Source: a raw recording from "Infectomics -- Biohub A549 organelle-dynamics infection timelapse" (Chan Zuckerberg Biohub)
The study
Live A549 human lung adenocarcinoma cells were imaged in 3D over time on Mantis, a combined label-free and light-sheet fluorescence microscope. With this marker pair, the archive holds 81 fields each of uninfected cells (well B2), dengue virus at MOI 5 (B3) and Zika virus at MOI 5 (B4), as a resource on organelle dynamics during infection.

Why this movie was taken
It is one of the Zika fields (well B4), not selected for what it shows, so it may be uneventful. Left panel, fluorescence: green is CAAX-mScarlet (plasma membrane), magenta is H2B-IFP (nucleus). Right panel: label-free phase of the same field, one plane. No channel reports which cells are infected. There are 11 frames, 120 min apart, from 5 to 25 h after infection (taking the archive's 'hours post perturbation' as the first frame); 0.260 µm per pixel. Fluorescence is a projection that may not span the cells' whole depth, shown with gamma 0.7 and fixed contrast; the brightest parts can saturate. Bleaching, drift and focus are uncorrected. Fields of one well can overlap, so they are not independent replicates.

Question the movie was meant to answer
How, if at all, do the shape, membrane, nuclei and number of cells in a Zika-exposed culture change between 5 and 25 h, compared with uninfected and dengue-exposed fields?

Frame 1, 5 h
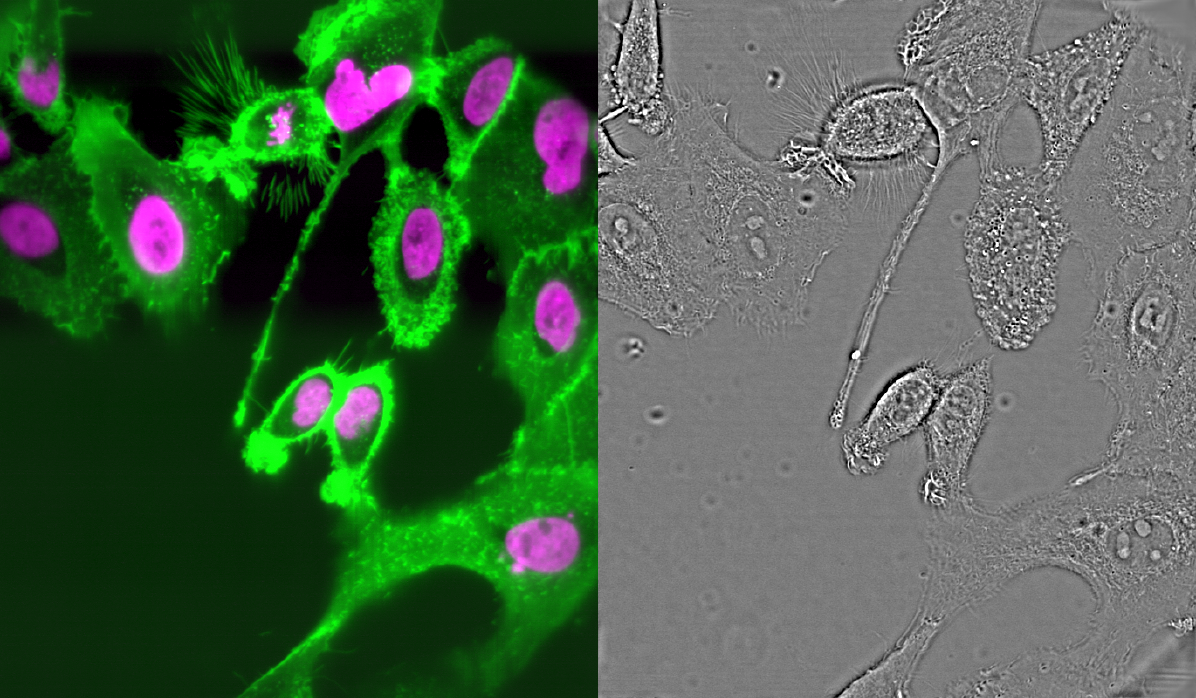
These are A549 cells, a human lung adenocarcinoma line that spreads on the substrate, crawls and divides about once a day. CAAX-mScarlet is held in the plasma membrane by its lipid anchor and outlines ruffles, protrusions and contacts, while H2B-IFP sits in chromatin and reports nuclear shape and mitosis. From other work, Zika enters by endocytosis, releases its RNA from acidified endosomes and replicates on remodelled ER around the nucleus, with new virus usually appearing from about half a day onward. The experiment asks whether that cytoplasmic programme alters cell shape, nuclei or division; nothing here identifies which cells are infected.

At 5 h the culture is sparse, attached and still cycling. One cell has rounded into mitosis, its H2B condensed into a ragged plate, probably late prometaphase or metaphase, while retraction fibres still tether it to its former footprint. Two small abutting cells with similar nuclei are probably recent daughters starting to respread. Most neighbours are flat, with smooth oval nuclei and clear nucleoli in phase. One cell trails a long, thin process, likely a tail left by migration, and its neighbour's membrane is densely ruffled. The large, deeply notched nucleus beside the mitotic cell may reflect this line's aneuploidy; so early, none of this need be viral.

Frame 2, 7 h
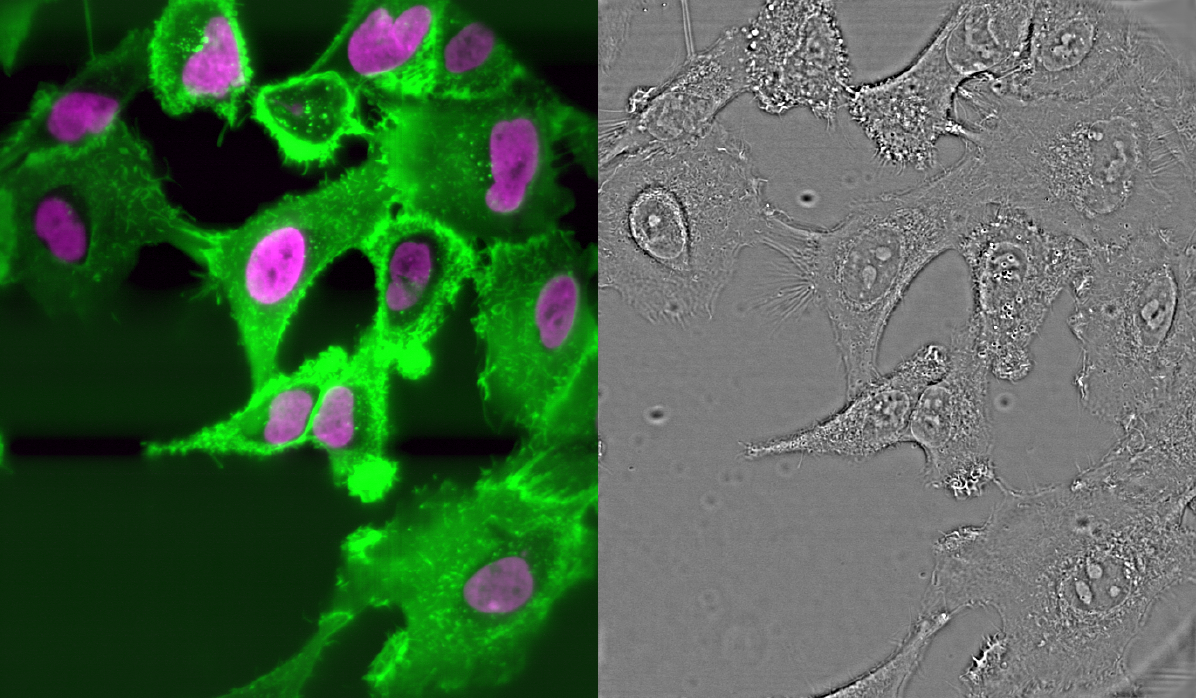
The culture spends these two hours closing its gaps by crawling and respreading. The cell with the brightest H2B nucleus has probably moved in from the left group, roughly 32 µm. It now bridges the clearing with thin arms reaching its neighbours, where actin-driven protrusion and contractile adhesions would supply the movement. The long process has gone, most simply retracted, as expected of a migration tail. The small paired cells stay joined along a thin shared membrane while they spread, and one extends a pointed process, supporting the recent-daughter reading.

No condensed plate remains, but no pair of small nuclei replaces it, so whether the mitotic cell divided is not shown. Close to its old site lies a thick, ruffled cell with CAAX-positive puncta, probably endocytic, and only a faint trace of H2B. It could be the same cell or a daughter, with chromatin lifted above the imaged depth, or a neighbour. A cell beside it has a notched nucleus with similar puncta gathered in the notch.

The densely ruffled cell's nucleus is now creased and its edge bulges. Crowding or migration could fold it; one such nucleus is not evidence of Zika.

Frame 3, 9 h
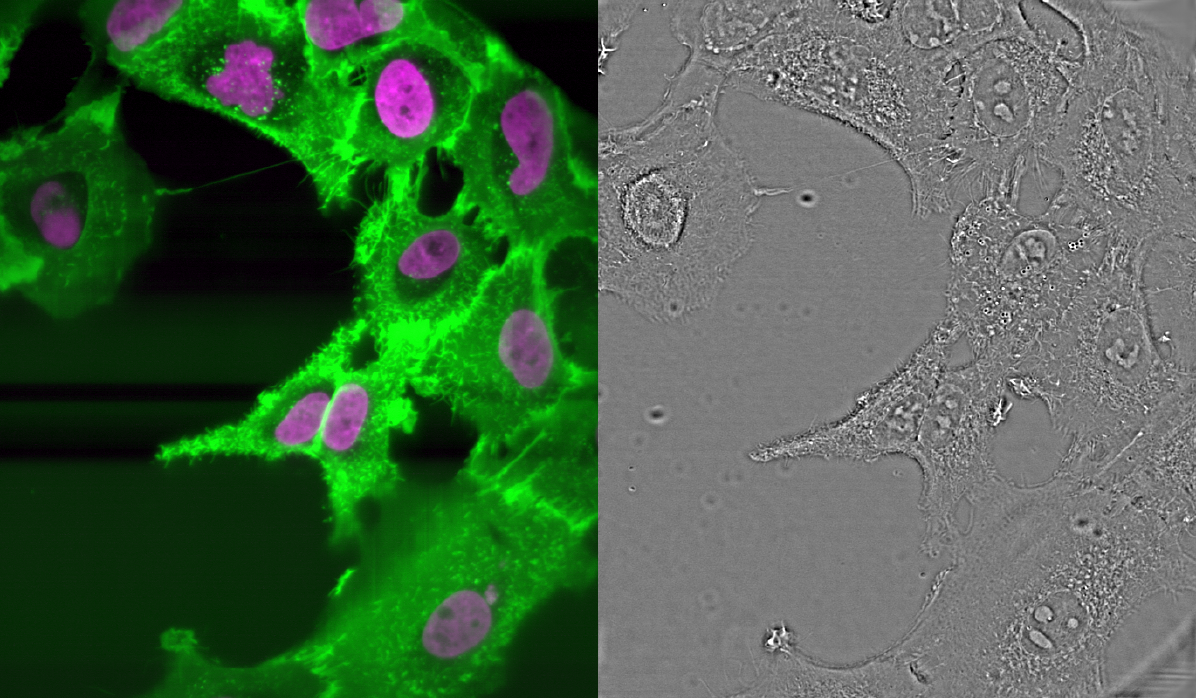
The culture reopens the central gap while its cells draw together along the far side. The bright-H2B cell withdraws its bridging arms and probably moves some 54 µm into the upper group, fast but plausible for single-cell crawling. A thin CAAX-positive strand still spans the clearing, perhaps a tether left by the broken contact. On the right, the ruffled cell flattens and meets its neighbours. Its nucleus is now a smooth oval and its edge bulge has gone, so the crease was a reversible deformation, weakening any viral reading. The paired cells remain joined.

The H2B-poor body has disappeared as a separate object, perhaps by respreading. Nearby, a cell with scattered puncta has a strongly lobed nucleus. It is most simply the cell whose notched nucleus, of the same area, lay about 9 µm away at 7 h; faulty exit by the mitotic cell is the alternative.

In the left cell, H2B is brighter on one side of the nucleus and fades gradually toward the other, inside a thickened granular ring already present in phase at 7 h. A tall nucleus tilting out of the imaged depth, ER remodelling by Zika and nuclear folding are all possible. A small H2B body beside the lower cell's nucleus may be a micronucleus or bleb.

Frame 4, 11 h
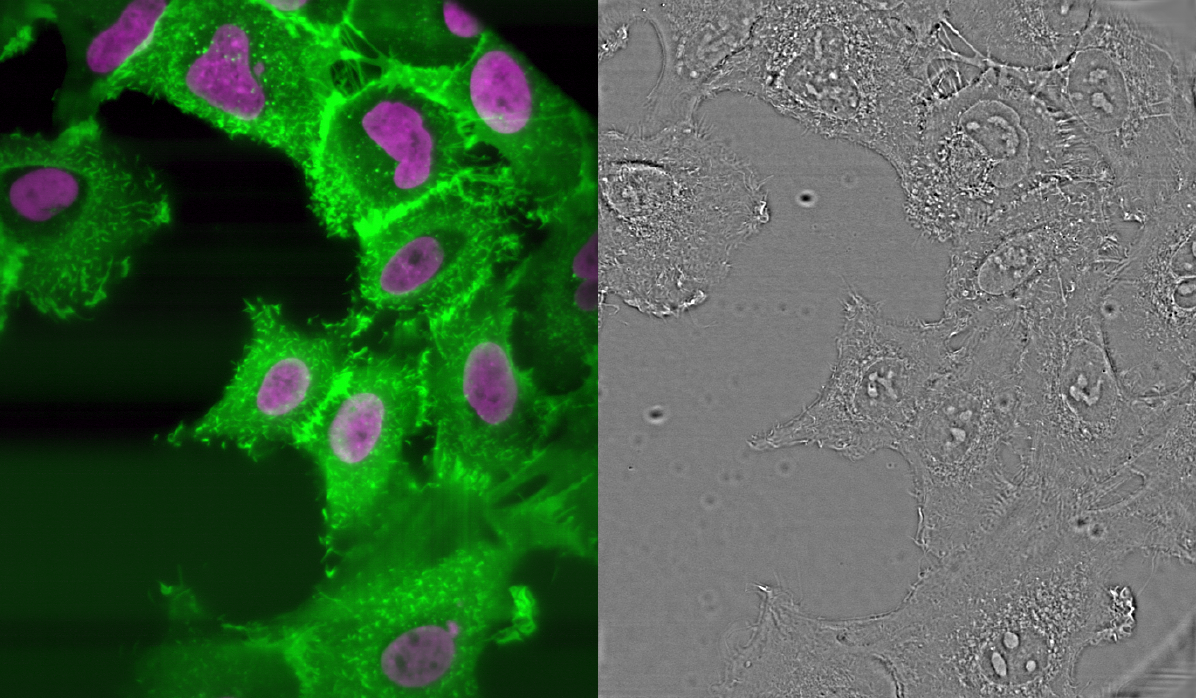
The right-hand group is knitting together. The gaps around the middle cell close to slits, a continuous CAAX-rich border now joins it to its upper neighbour, and the space beside the paired cells fills. The pair itself spreads, its nuclei separating from roughly 11 to 22 µm while contact is kept, as expected of respreading daughters. No condensed mitotic plate is visible.

The left cell's H2B again fills most of a smooth oval nucleus, so its one-sidedness fluctuates; a CAAX-poor rim and granular cytoplasm still surround it, so neither remodelling nor tilting is excluded. The strand across the clearing has gone. The lower cell's small H2B body moves with its nucleus, fitting an attached bleb or a micronucleus.

The upper cell now has a kidney-shaped nucleus cupping a rounded granular body in phase. In A549 cells elsewhere, Zika replication vesicles gather on one side of the nucleus at the centrosomal region (PMC13288479), making it a candidate, though an ordinary centrosome-Golgi area could look alike. The neighbour's nucleus was already bent at 9 h and an oval one now lies there; matching areas suggest the two cells exchanged places, although both nuclei could have reshaped. The bright-H2B cell can no longer be followed securely.

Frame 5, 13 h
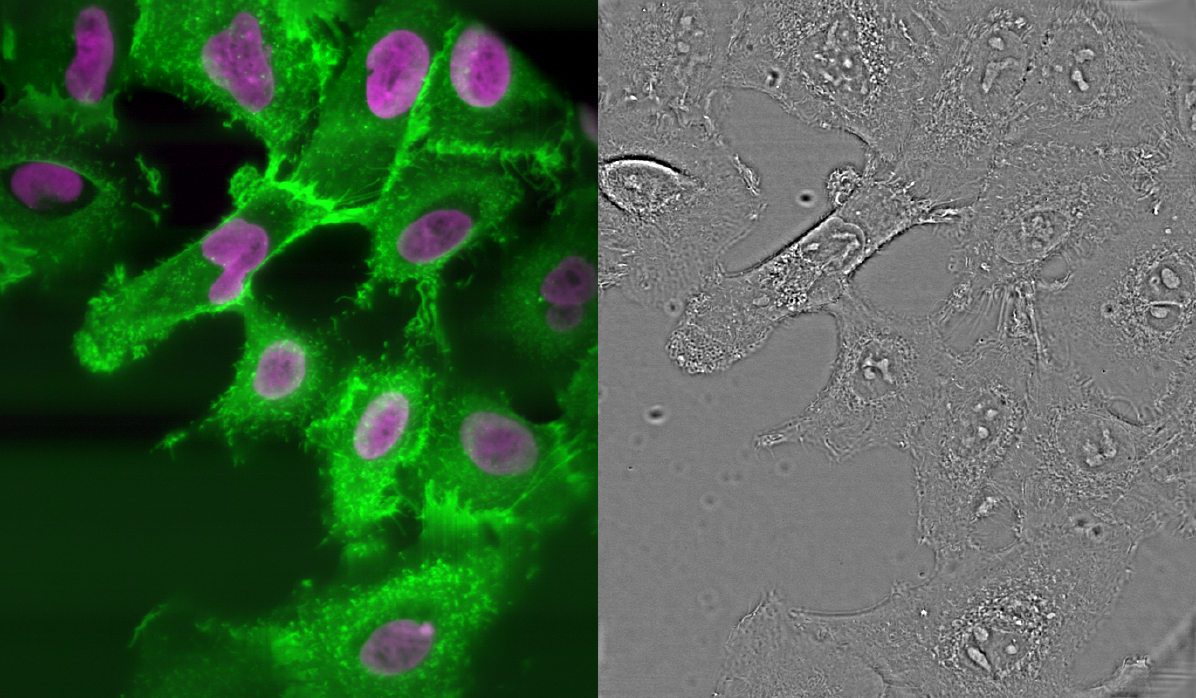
The kidney-nucleus cell has probably polarised and crawled out of the upper group, its nucleus moving about 53 µm into the clearing. It is now long and narrow, with a ruffled blunt front, while CAAX-rich strands still anchor its rear to neighbours, as if adhesions there release slowly. An oval nucleus, probably a neighbour's, fills the vacated place.

The mover's nucleus stays deeply lobed throughout, so the notch is not just local crowding. The notched nucleus at 5 h shows that such shapes can pre-exist, perhaps through aneuploidy, though a viral contribution remains possible.

Gaps reopen beside the middle cell, leaving membrane strands that look like retraction fibres. The paired cells' nuclei separate to about 30 µm and their bright shared border breaks up.

The left cell's H2B is again uneven, notched along one edge beside granular cytoplasm within a phase-bright rim. Its recurrence suggests a lasting neighbour of the nucleus, such as clustered organelles pressing on it, or a fold. On the right, a cell has a smaller H2B lobe or second nucleus, possibly from an earlier faulty mitosis. No mitotic figures are visible.

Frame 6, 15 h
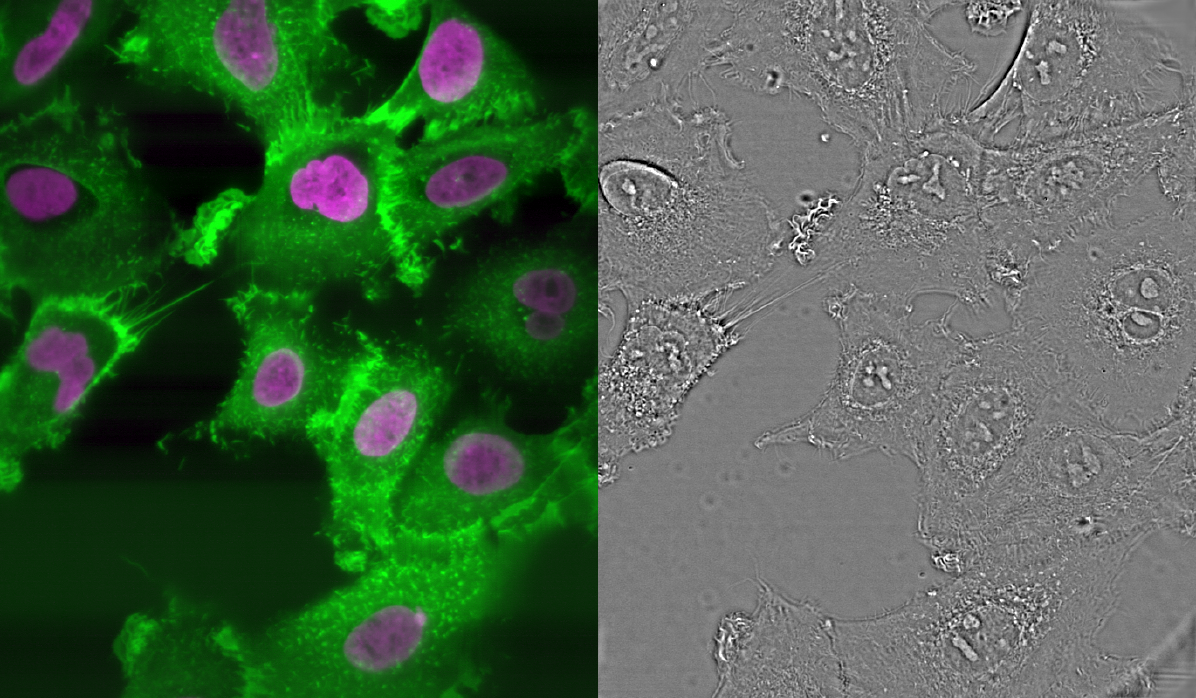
The kidney-nucleus cell breaks free of the upper group and crawls on across the clearing, its nucleus advancing about 52 µm more to end below the left cell. Taut CAAX-positive retraction fibres trail from its rear along its former path, supporting the slow-release reading at 13 h. Its nucleus stays deeply lobed in its new surroundings, again favouring a shape carried by the cell itself over local crowding.

The space it left is filled by a bright-H2B neighbour, probably the upper cell whose oval nucleus moved about 34 µm. It spreads a broad sheet with a densely ruffled front towards the left cell. If this is the same cell, its nucleus became scalloped within two hours, perhaps by folding during migration; an unseen faulty mitosis is less likely but possible.

The left cell's H2B is again even, so its asymmetry fluctuates. The right-hand cell keeps two unequal nuclear bodies, each containing a nucleolus, fitting an older division error. Ruffling appears at several free edges, with no clear vacuolation, death or mitosis.

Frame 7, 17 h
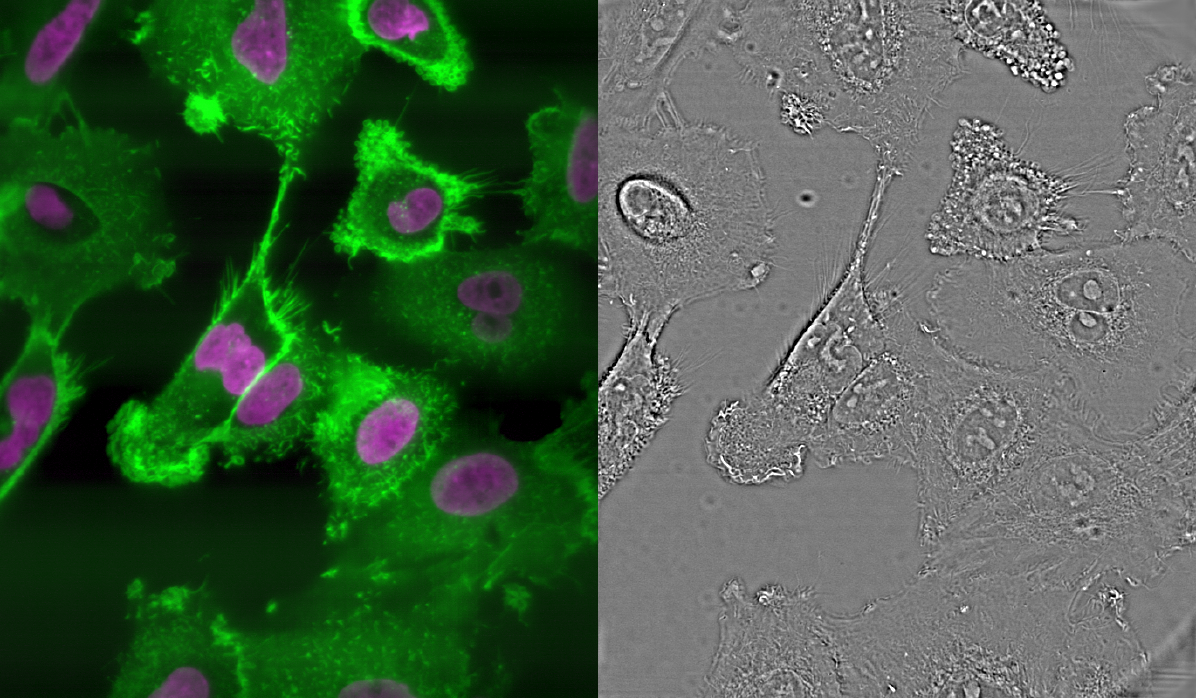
The upper group breaks apart. Its bright-H2B cell crawls about 50 µm into the clearing behind a broad, ruffled front, pulling a long CAAX-rich tail that still grips the upper cell. It presses against one of the paired cells along a bright shared border. Its nucleus stays deeply lobed, so the scalloping at 15 h was not a passing fold.

Two right-hand neighbours, probably the oval-nucleus cells of 15 h, have lost contacts and contracted. Their edges are covered in round blebs, refractile in phase, and the lower one keeps retraction fibres; both nuclei are now indented, and the lower one's projected area falls from about 200 to 125 µm². Actomyosin contraction after losing contacts could do this, as could early death or a Zika cytopathic effect. Their chromatin is not condensed into balls or fragmented, so death is unproven.

The left cell's H2B is one-sided again, beside an area poor in both markers but inside the phase-bright rim. That area is granular in phase, so packed cytoplasm beside or under the nucleus fits better than a clear vacuole; a nucleus tilted out of the imaged depth could add to it. No mitosis is visible.

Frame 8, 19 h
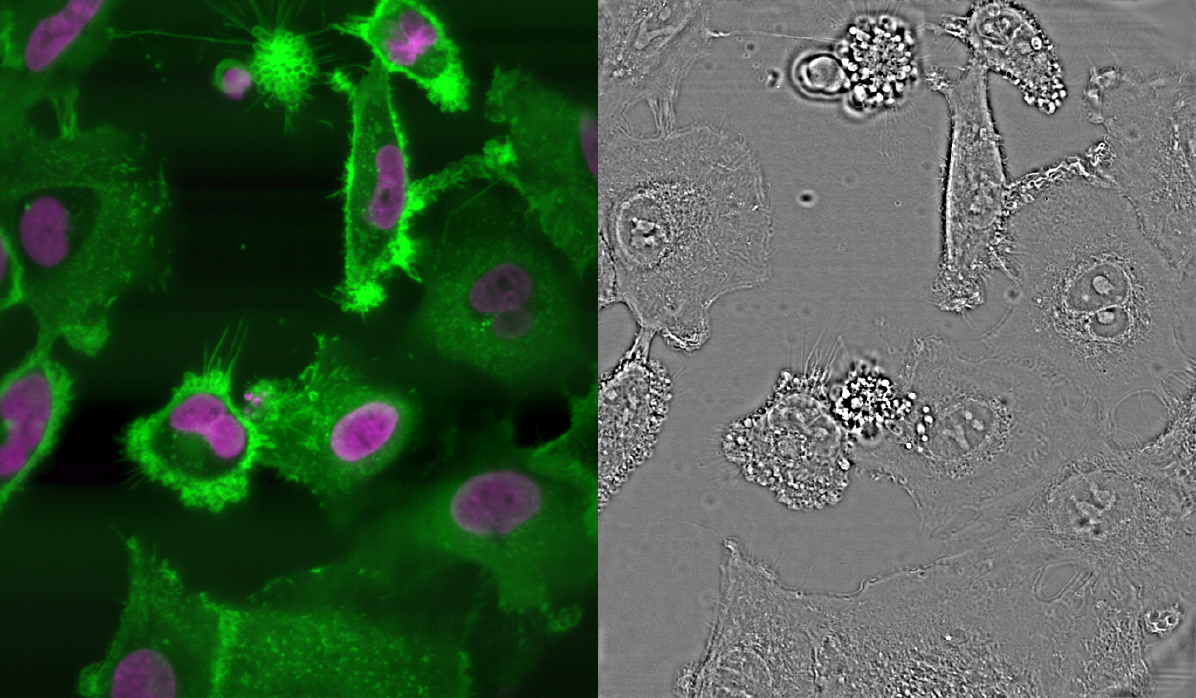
Two cells have probably died by apoptosis within this interval, the first convincing deaths in the field. The former paired cell pressed against the bright-H2B migrant is replaced by refractile, membrane-bound blebs holding small H2B fragments, as when caspases cut up chromatin and drive actomyosin blebbing. Its neighbour's edge touches this debris and may be starting to engulf it. The upper cell has collapsed into a blebbed ball tethered by thin fibres, with compacted H2B in a separate round body beside it.

The migrant has lost its tail, rounded and blebbed over trailing retraction fibres, perhaps because the upper cell it gripped collapsed. Its bilobed nucleus remains intact, wrapped around a round granular body in phase.

The lower contracted cell of 17 h has respread into a polarised, elongated shape, so its blebbing was reversible. The other still blebs, and its nucleus is pleated into radial lobes; nucleoli remain visible, so this is a folded interphase nucleus rather than a mitotic figure. The left cell's H2B is even again, but a granular, CAAX-poor area still lies beside its nucleus.

In A549 cells elsewhere, epidemic Zika strains gave no detectable apoptosis at 24 h, and a faster laboratory clone about 10% (PMC6912272). Background death or stress is therefore as possible as a viral cause.

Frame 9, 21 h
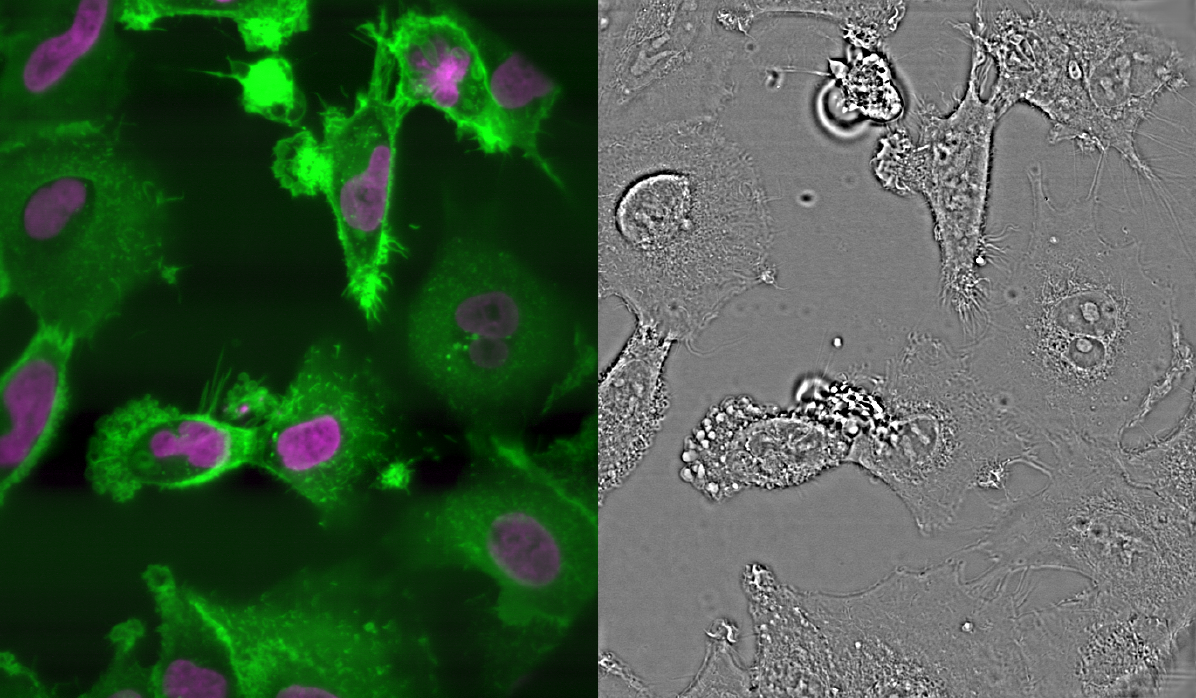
The two dead cells are not joined by any clear new death; stressed survivors respread and re-form contacts instead. The upper corpse shrinks into a dense, CAAX-rich body with a phase-clear balloon, as when apoptotic blebbing gives way to secondary necrosis. A cell entering the field touches it, so handling by neighbours is possible. The other corpse keeps fewer visible H2B fragments and still lies outside, so engulfment is unproven.

The migrant flattens against its neighbour, whose nucleus moves about 14 µm toward it, and their contact becomes a broad CAAX-rich border. Its blebs now gather at the far side, suggesting contact-polarised actomyosin rather than death.

The right-hand blebbing cell has also respread, against a newly arrived nucleus, while retraction fibres mark where a neighbour pulled away. Its own nucleus stays pleated into radial lobes although the cell has flattened, so contraction alone does not explain the folding, and small CAAX-ringed vesicles lie beside it. The elongated cell tapers and its nucleus is squeezed into a narrow lobe.

The left cell's H2B is nearly even, with a thin CAAX-poor crescent along one edge. A sharp phase-bright arc caps the nucleus, which suggests that this part of the cell stands tall.

